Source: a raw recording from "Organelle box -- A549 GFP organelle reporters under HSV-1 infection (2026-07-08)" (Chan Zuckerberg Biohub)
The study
Live A549 human lung adenocarcinoma cells, each well carrying one GFP-tagged organelle marker (SEC61B, TOMM20, TOMM70, PEX3 or ATP1B3), are filmed uninfected or with mCherry-tagged herpes simplex virus 1 (HSV-1) at MOI 3.

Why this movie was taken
It is one field of a systematic collection, not chosen for what it shows, and may be uneventful. For this marker there are 32 infected fields (wells B4, C4) and 18 uninfected fields (A4, D4); fields of one well may overlap. Here virus was added. Four panels show the same field: top left, GFP-PEX3 (peroxisomes), maximum projection that may not span the whole cell depth; top right, label-free phase, one plane; bottom left, viral mCherry, which fills infected cells, one plane; bottom right, Hoechst (DNA), one plane. Spinning-disk confocal, 0.351 µm per pixel. Seven frames, at 0, 3, 6, 9, 12, 15 and 18 h after virus addition; cells can move, divide or detach unseen between frames. Fluorescence is reduced in size, gamma 0.7, fixed contrast; the brightest parts can saturate. Bleaching, drift and focus are uncorrected.

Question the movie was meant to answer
Do the peroxisome signal, cell shape, nuclei and viral mCherry change over 18 h after virus addition, and if so when and in which cells?

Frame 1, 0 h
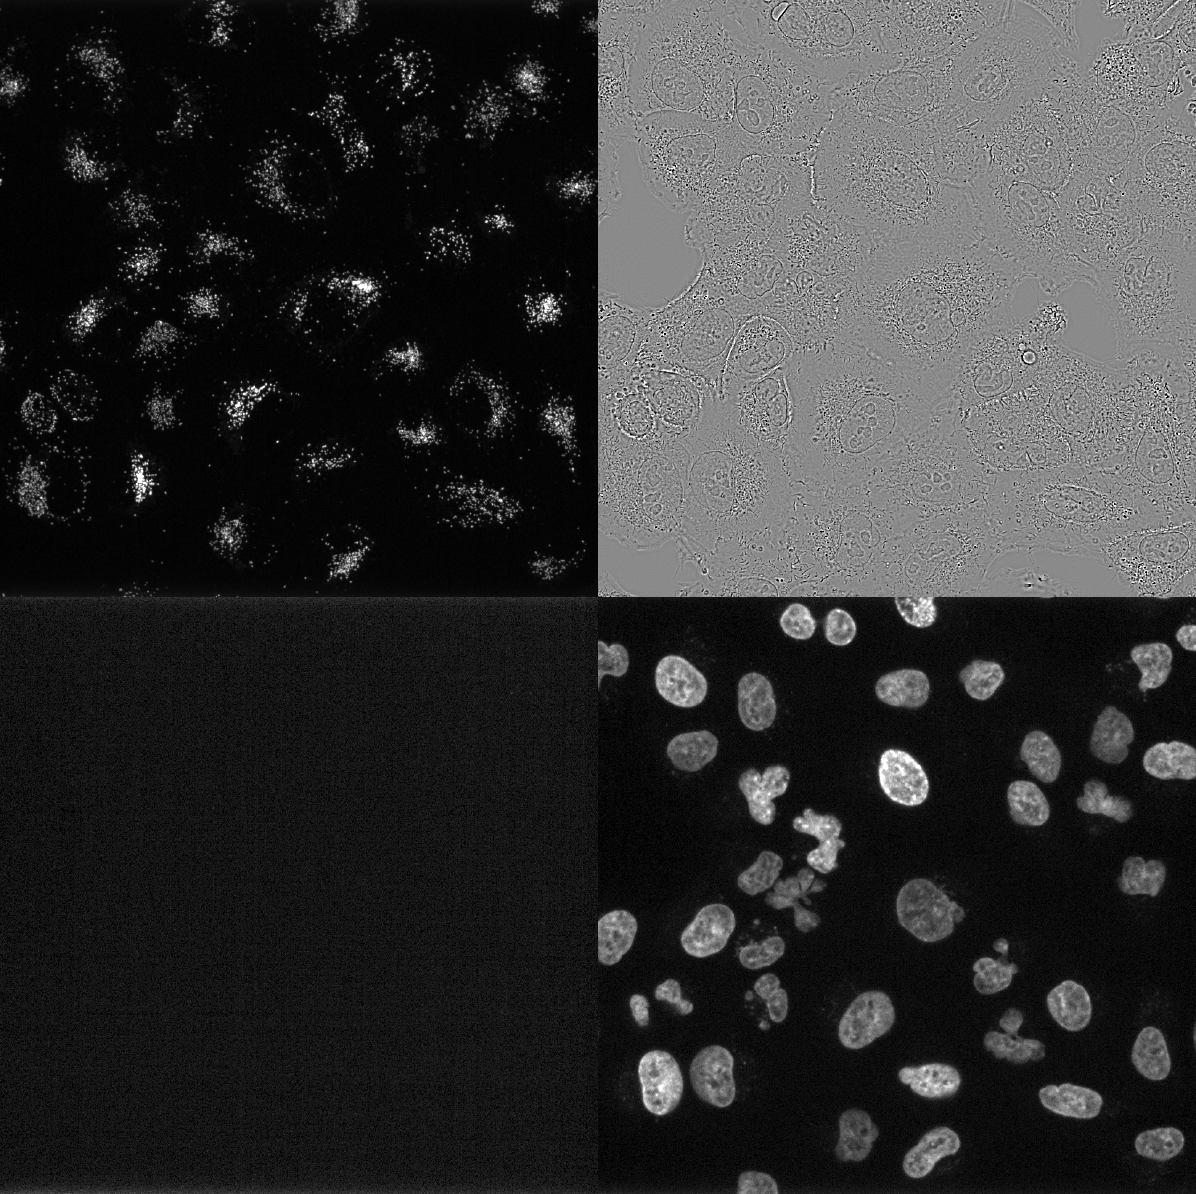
The A549 cells form a nearly confluent epithelial sheet and have not yet begun detectable viral gene expression: viral mCherry is at background in every cell. At MOI 3 most cells should meet virus, but incoming capsids must travel along microtubules to nuclear pores and release their DNA before the reporter can be made.

PEX3 sits in the peroxisomal membrane, where it docks PEX19 to bring in other membrane proteins. Peroxisomes oxidise very-long-chain fatty acids, make plasmalogen precursors and host some MAVS antiviral signalling. In other work, herpesviruses increased peroxisome number, so the movie can test whether infection alters their abundance or placement here. At this point they are separate puncta, often gathered on one side of the nucleus, probably around the microtubule-organising centre, and GFP brightness varies between cells.

The cells are flat and spread, with granular cytoplasm and visible nucleoli. Many nuclei are smooth ovals with nucleoli excluding Hoechst, but a sizeable minority are lobed or fragmented, some with micronuclei. Because these are present at the start and their cells are still spread, I suspect earlier chromosome missegregation rather than infection or widespread apoptosis. They must not be scored later as viral damage; new chromatin changes, rounding and mCherry would be the informative signs.

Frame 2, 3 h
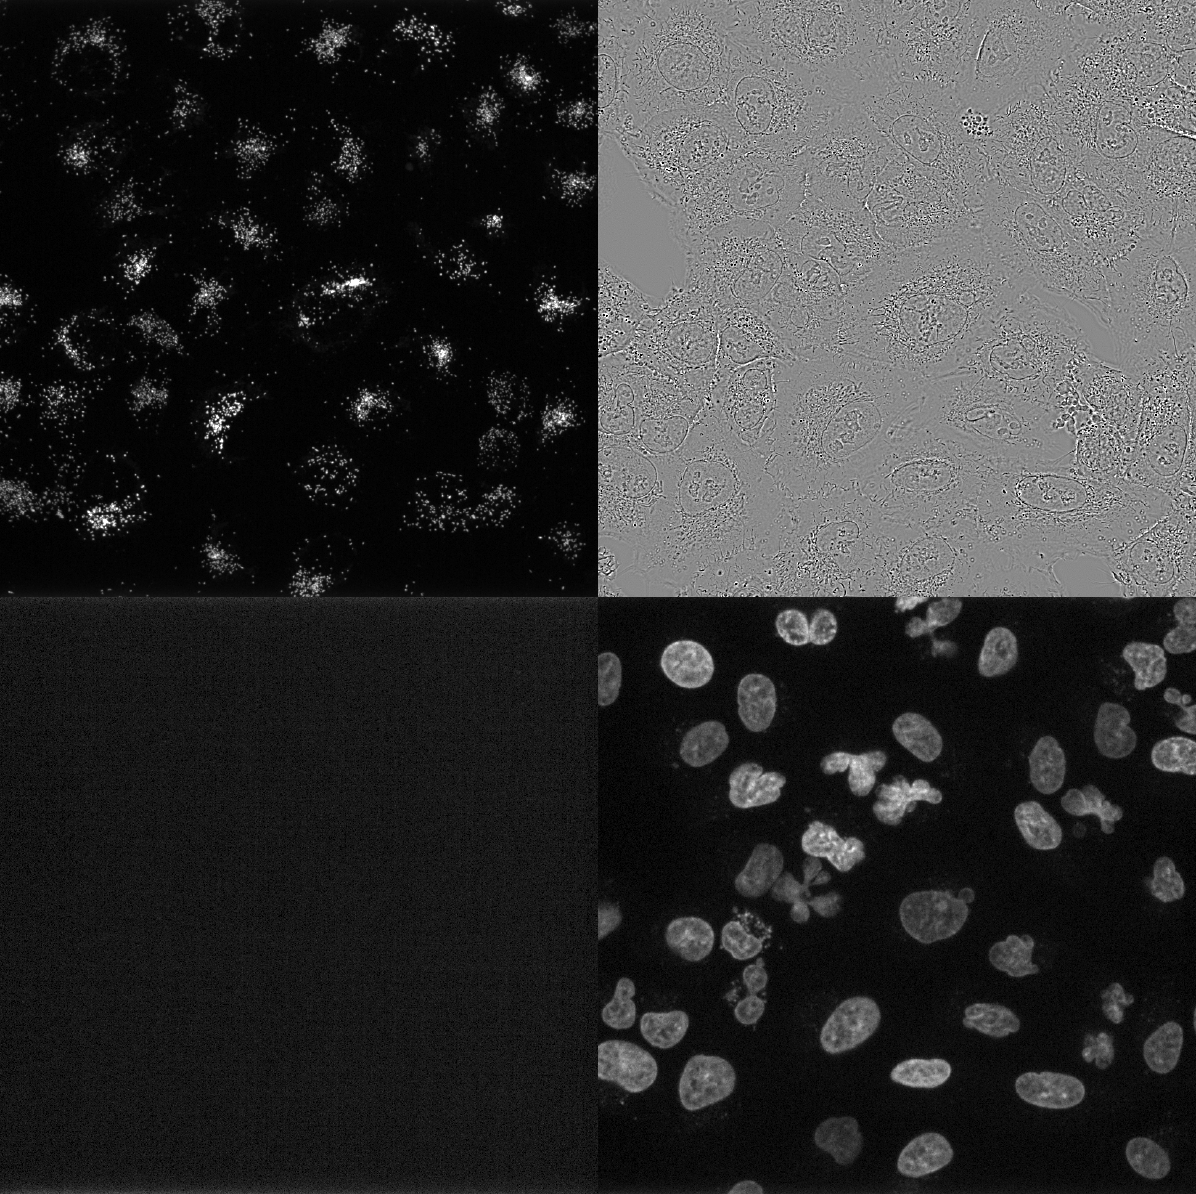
The sheet is still behaving as a growing epithelium, and viral mCherry stays at background in every cell. This fits the lag in which HSV-1 enters and starts early transcription, so it does not show that the cells are uninfected.

Some cells probably divided. The brightest oval nucleus, in a large cell above the centre, has been replaced by two lobed nuclei, and its wide peroxisome field by smaller clusters. A similar replacement of one oval nucleus by two small lobed ones appears toward the lower right, with a peroxisome group beside each. Mitosis itself fell between frames, so these pairings are inferred. They strengthen the missegregation idea, perhaps aggravated by Hoechst and light. The small pair of cells at the left has spread and its nuclei have enlarged, as daughters do after division.

Peroxisomes remain discrete and mostly juxtanuclear. One large central cell packs them into a tighter bar beside its nucleus, but there is no sheet-wide change to attribute to virus.

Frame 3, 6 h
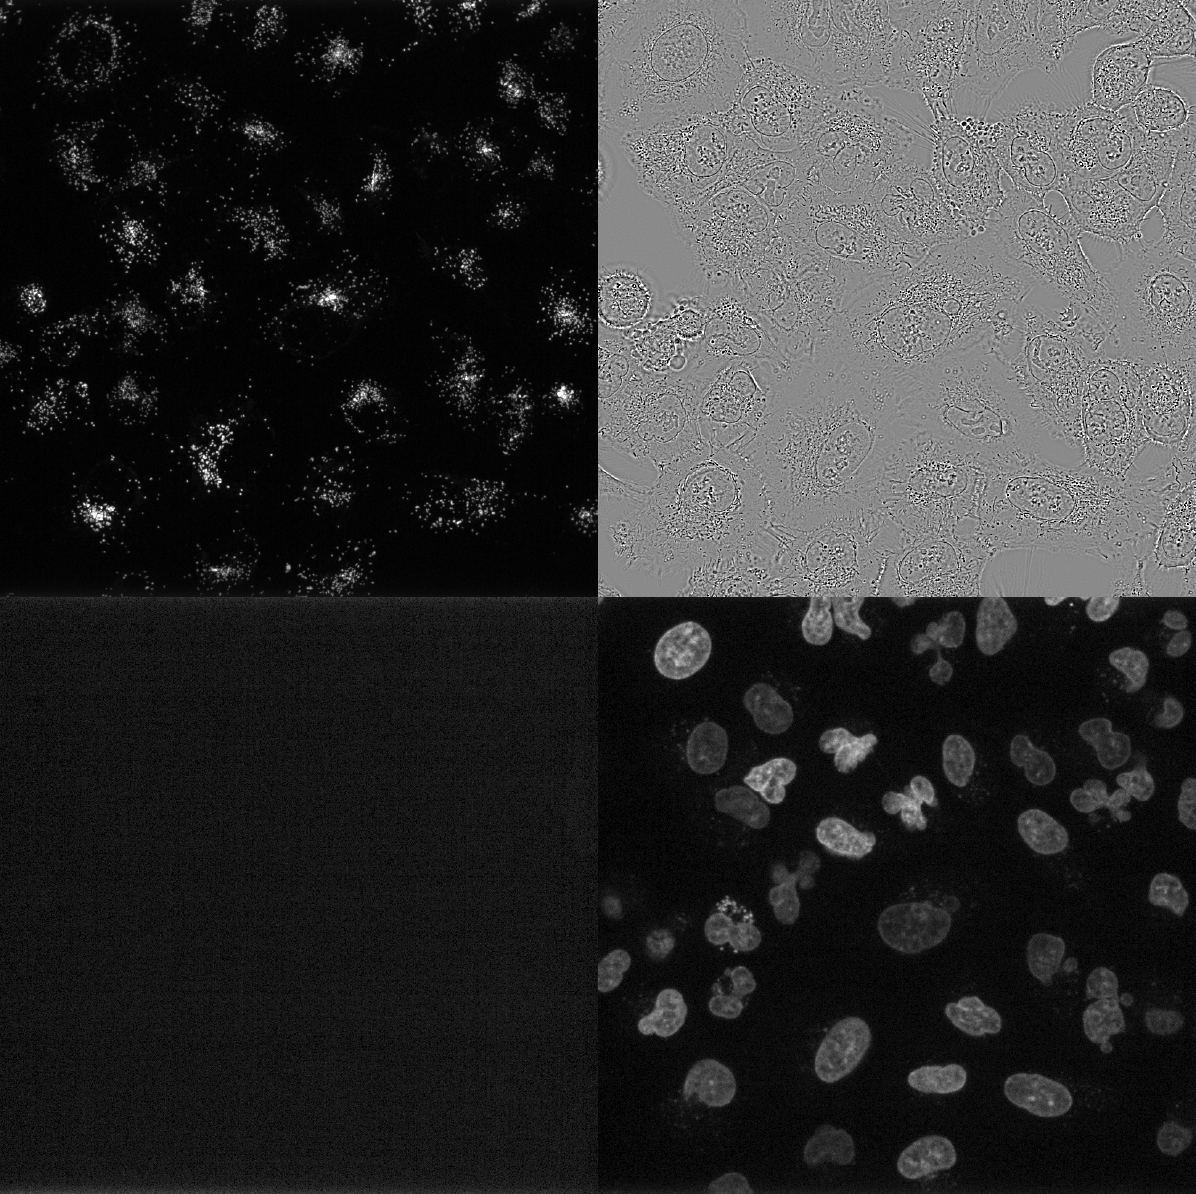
The epithelial sheet is loosening while viral mCherry remains at background. Several cells at the left edge and upper right have rounded up, and gaps bordered by thin retraction fibres have opened, raising bare substrate from about 4 to 7% of the field. The upper-right rounded cells keep bean-shaped or crescent nuclei, which argues against mitosis there; the left-edge nuclei are too faint or out of focus to judge. Uninfected fields imaged on the same schedule closed their gaps or stayed closed, so phototoxicity or routine migration alone is a poor explanation. Early viral action on adhesion and actin is more likely, although no reporter yet links these individual cells to infection.

Peroxisomes remain discrete, but their summed PEX3 signal has dipped by about a sixth since 3 h, which uninfected fields do not show; cells thickening beyond the projection could contribute. The bar in the large central cell has shortened into a juxtanuclear focus with scattered puncta, probably through motor-driven transport along microtubules.

The small lobed nuclei at the lower right have probably enlarged and now adjoin within what looks like one cell, raising the possibility of failed cytokinesis. Many nuclei stain more faintly without new condensation; uninfected nuclei fade too, though less, so bleaching plus focus may explain it.

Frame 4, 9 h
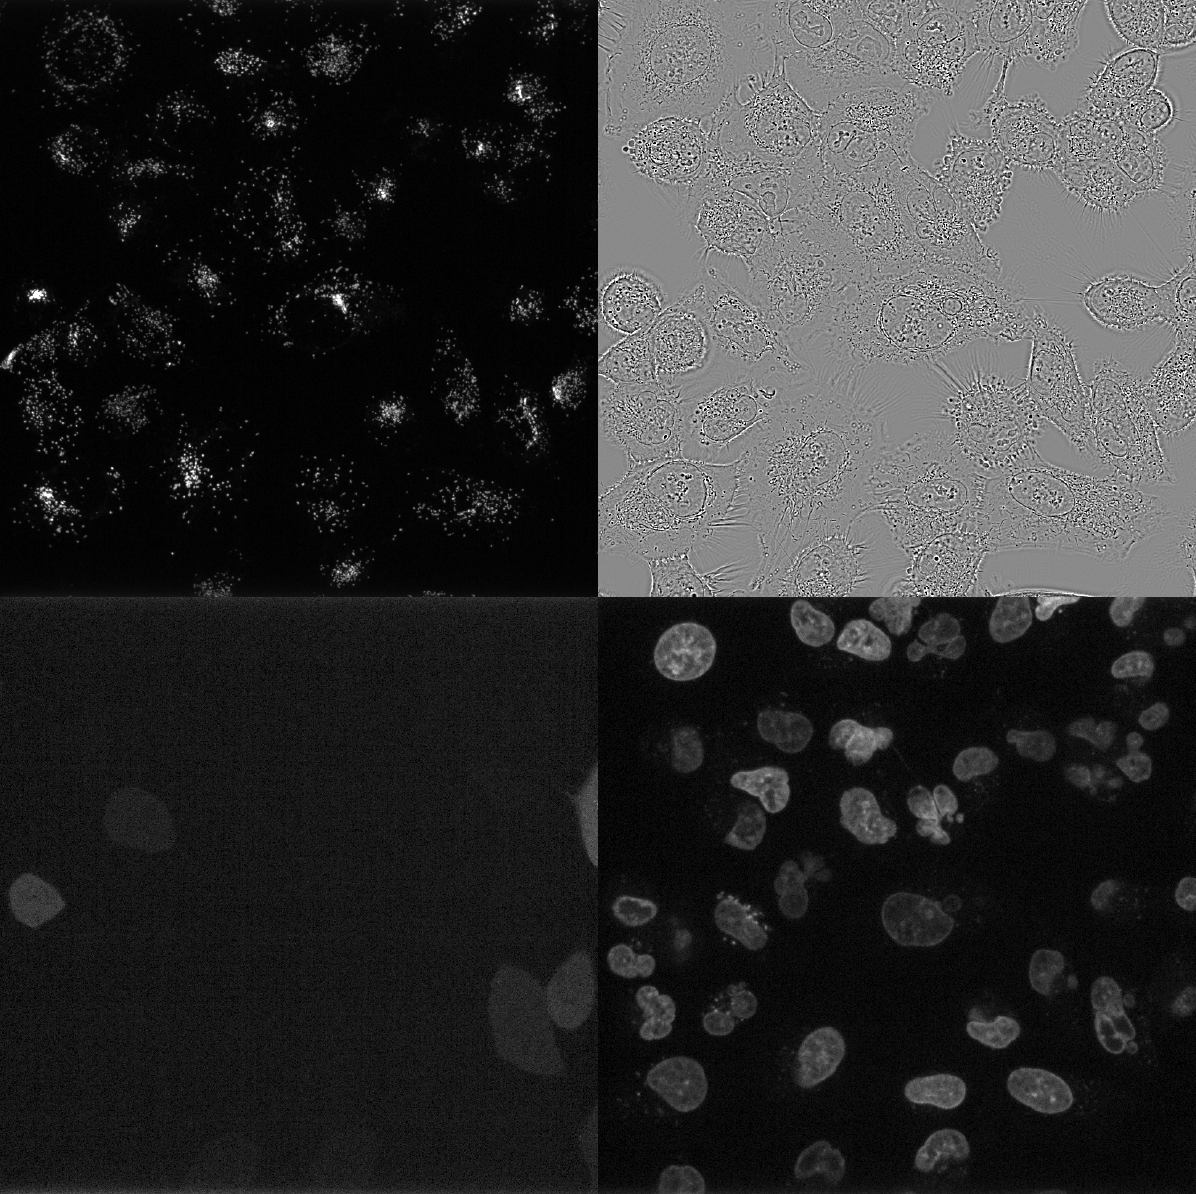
HSV-1 gene expression has become detectable between 6 and 9 h, unevenly across the sheet. Viral mCherry now fills the rounded left-edge cell, a contracted cell to its upper right, two neighbours toward the lower right and one at the right edge; a few others are barely above background. This links the left-edge rounding to infection. The retracting upper-right cells lack clear mCherry, so their individual cause stays open, but bare substrate has doubled to about 14% while uninfected fields kept closing or stayed closed, which favours an infection effect ahead of the reporter over imaging stress.

Two mCherry-positive cells show new chromatin clearing: the left-edge nucleus has a bright Hoechst rim around a dark interior, and a lower-right nucleus, solid at 6 h, now contains hollow lobes. Expanding viral replication compartments probably push host chromatin outward, as live imaging of HSV-1 has shown elsewhere (PMC6832731).

Peroxisomes are packed tightly in the left-edge cell but remain dispersed in some positive cells. The central mCherry-negative cell keeps a dense juxtanuclear focus, now drawn into a short wedge, so clustering alone does not report infection.

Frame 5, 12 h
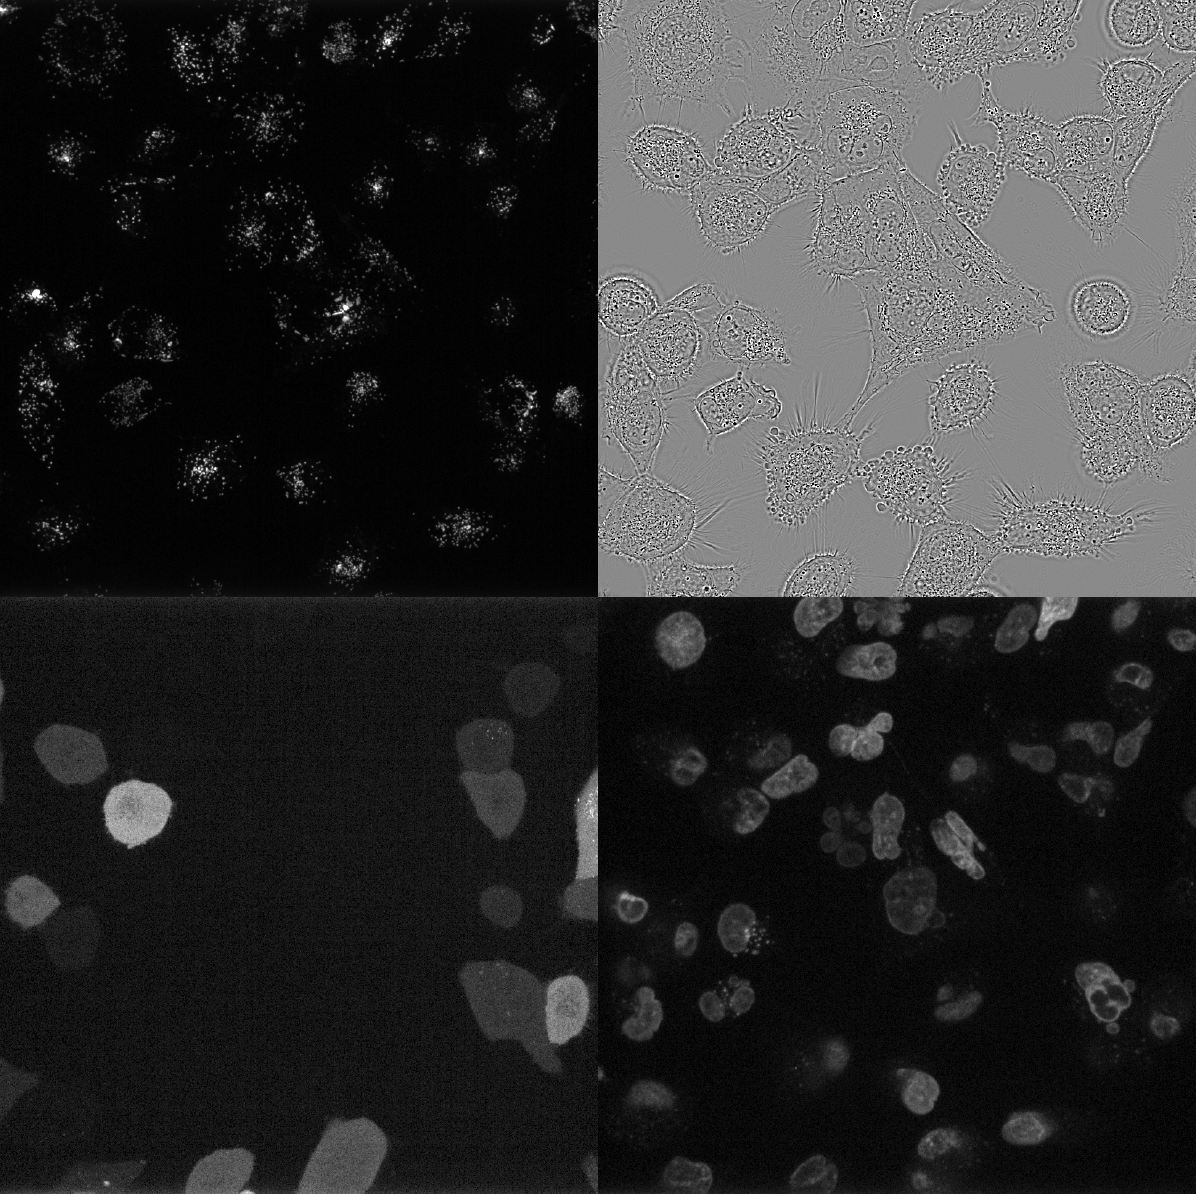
Viral gene expression has spread and intensified: clear mCherry has gone from about five cells to about seventeen, counting those cut by the border. The contracted upper-left cell brightened more than tenfold, while the earlier left-edge cell only about doubled. Infection is therefore asynchronous, probably because entry, genome delivery or host restraint differs between cells; onset varied by more than 3 h between cells in another HSV-1 reporter study (PMC5671993). Several retracting upper-right cells are now positive, so the reporter lagged behind rounding there, and infection is a stronger explanation for it.

Replication compartments are probably expanding. Hoechst-bright rims or septa surround dark interiors in newly positive upper-left and upper-right nuclei, and the hollow lobes at the lower right have grown.

Gaps now cover about a quarter of the field. Lower-central cells without clear mCherry have also contracted onto retraction fibres; because uninfected fields do not do this, early infection or signals from infected neighbours are likelier than imaging stress. One of their nuclei looks small and blurred, probably lifted out of focus as the cell thickened. The central negative cluster stays spread.

Peroxisomes are packed in the left-edge cell, sparse in the brightly positive upper-left cell and dispersed in a lower-right one. Two mCherry-negative cells, one left of centre and the large central one, carry rods or rings of PEX3 as well as puncta, so shape changes also occur without detectable reporter.

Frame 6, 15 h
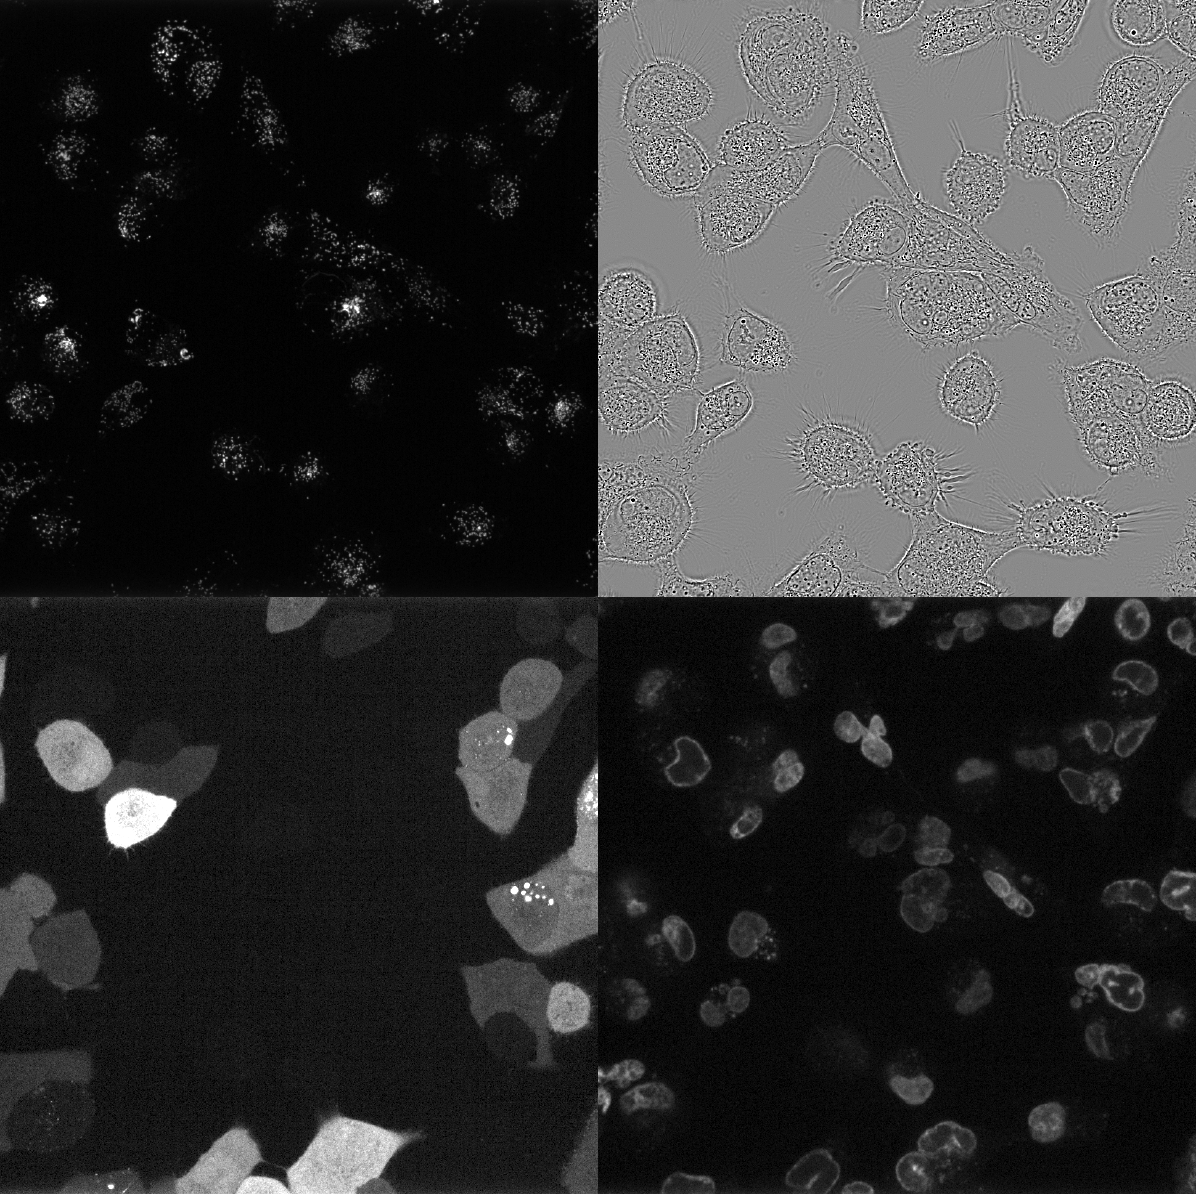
The infection is moving deeper into its productive programme. About thirty cells, counting those at the border, now have detectable viral mCherry, and most earlier positives have brightened, the upper-left cell partly to saturation. New positives often lie beside bright cells, but 15 h cannot separate local spread from late onset of the original infection.

Chromatin is forming thin peripheral rims in more mCherry-positive nuclei, including a crescent at the upper left. In the lower-right nucleus, the septa between hollow lobes have broken up, probably as replication compartments coalesced.

mCherry globules, only fine specks in one upper-right cell at 12 h, now stand out in upper-right cells and reach about 3 µm in a right-side cell. Lysosomal accumulation, engulfed debris or protein aggregates could explain them.

The flat upper-left corner cell has apparently rounded with only faint mCherry, again suggesting contraction precedes clear reporter signal. Parts of the central negative cluster have also contracted, and gaps reach about 30% of the field while uninfected sheets stay nearly closed.

Peroxisomes have gathered tightly in a brightening left-side cell, but stay dispersed in other positives. The large negative central cell holds a compact focus. In the negative cell left of centre, PEX3 now outlines rings up to about 4 µm across, too large for ordinary peroxisomes; they may be swollen or clustered peroxisomes, or PEX3 on another membrane.

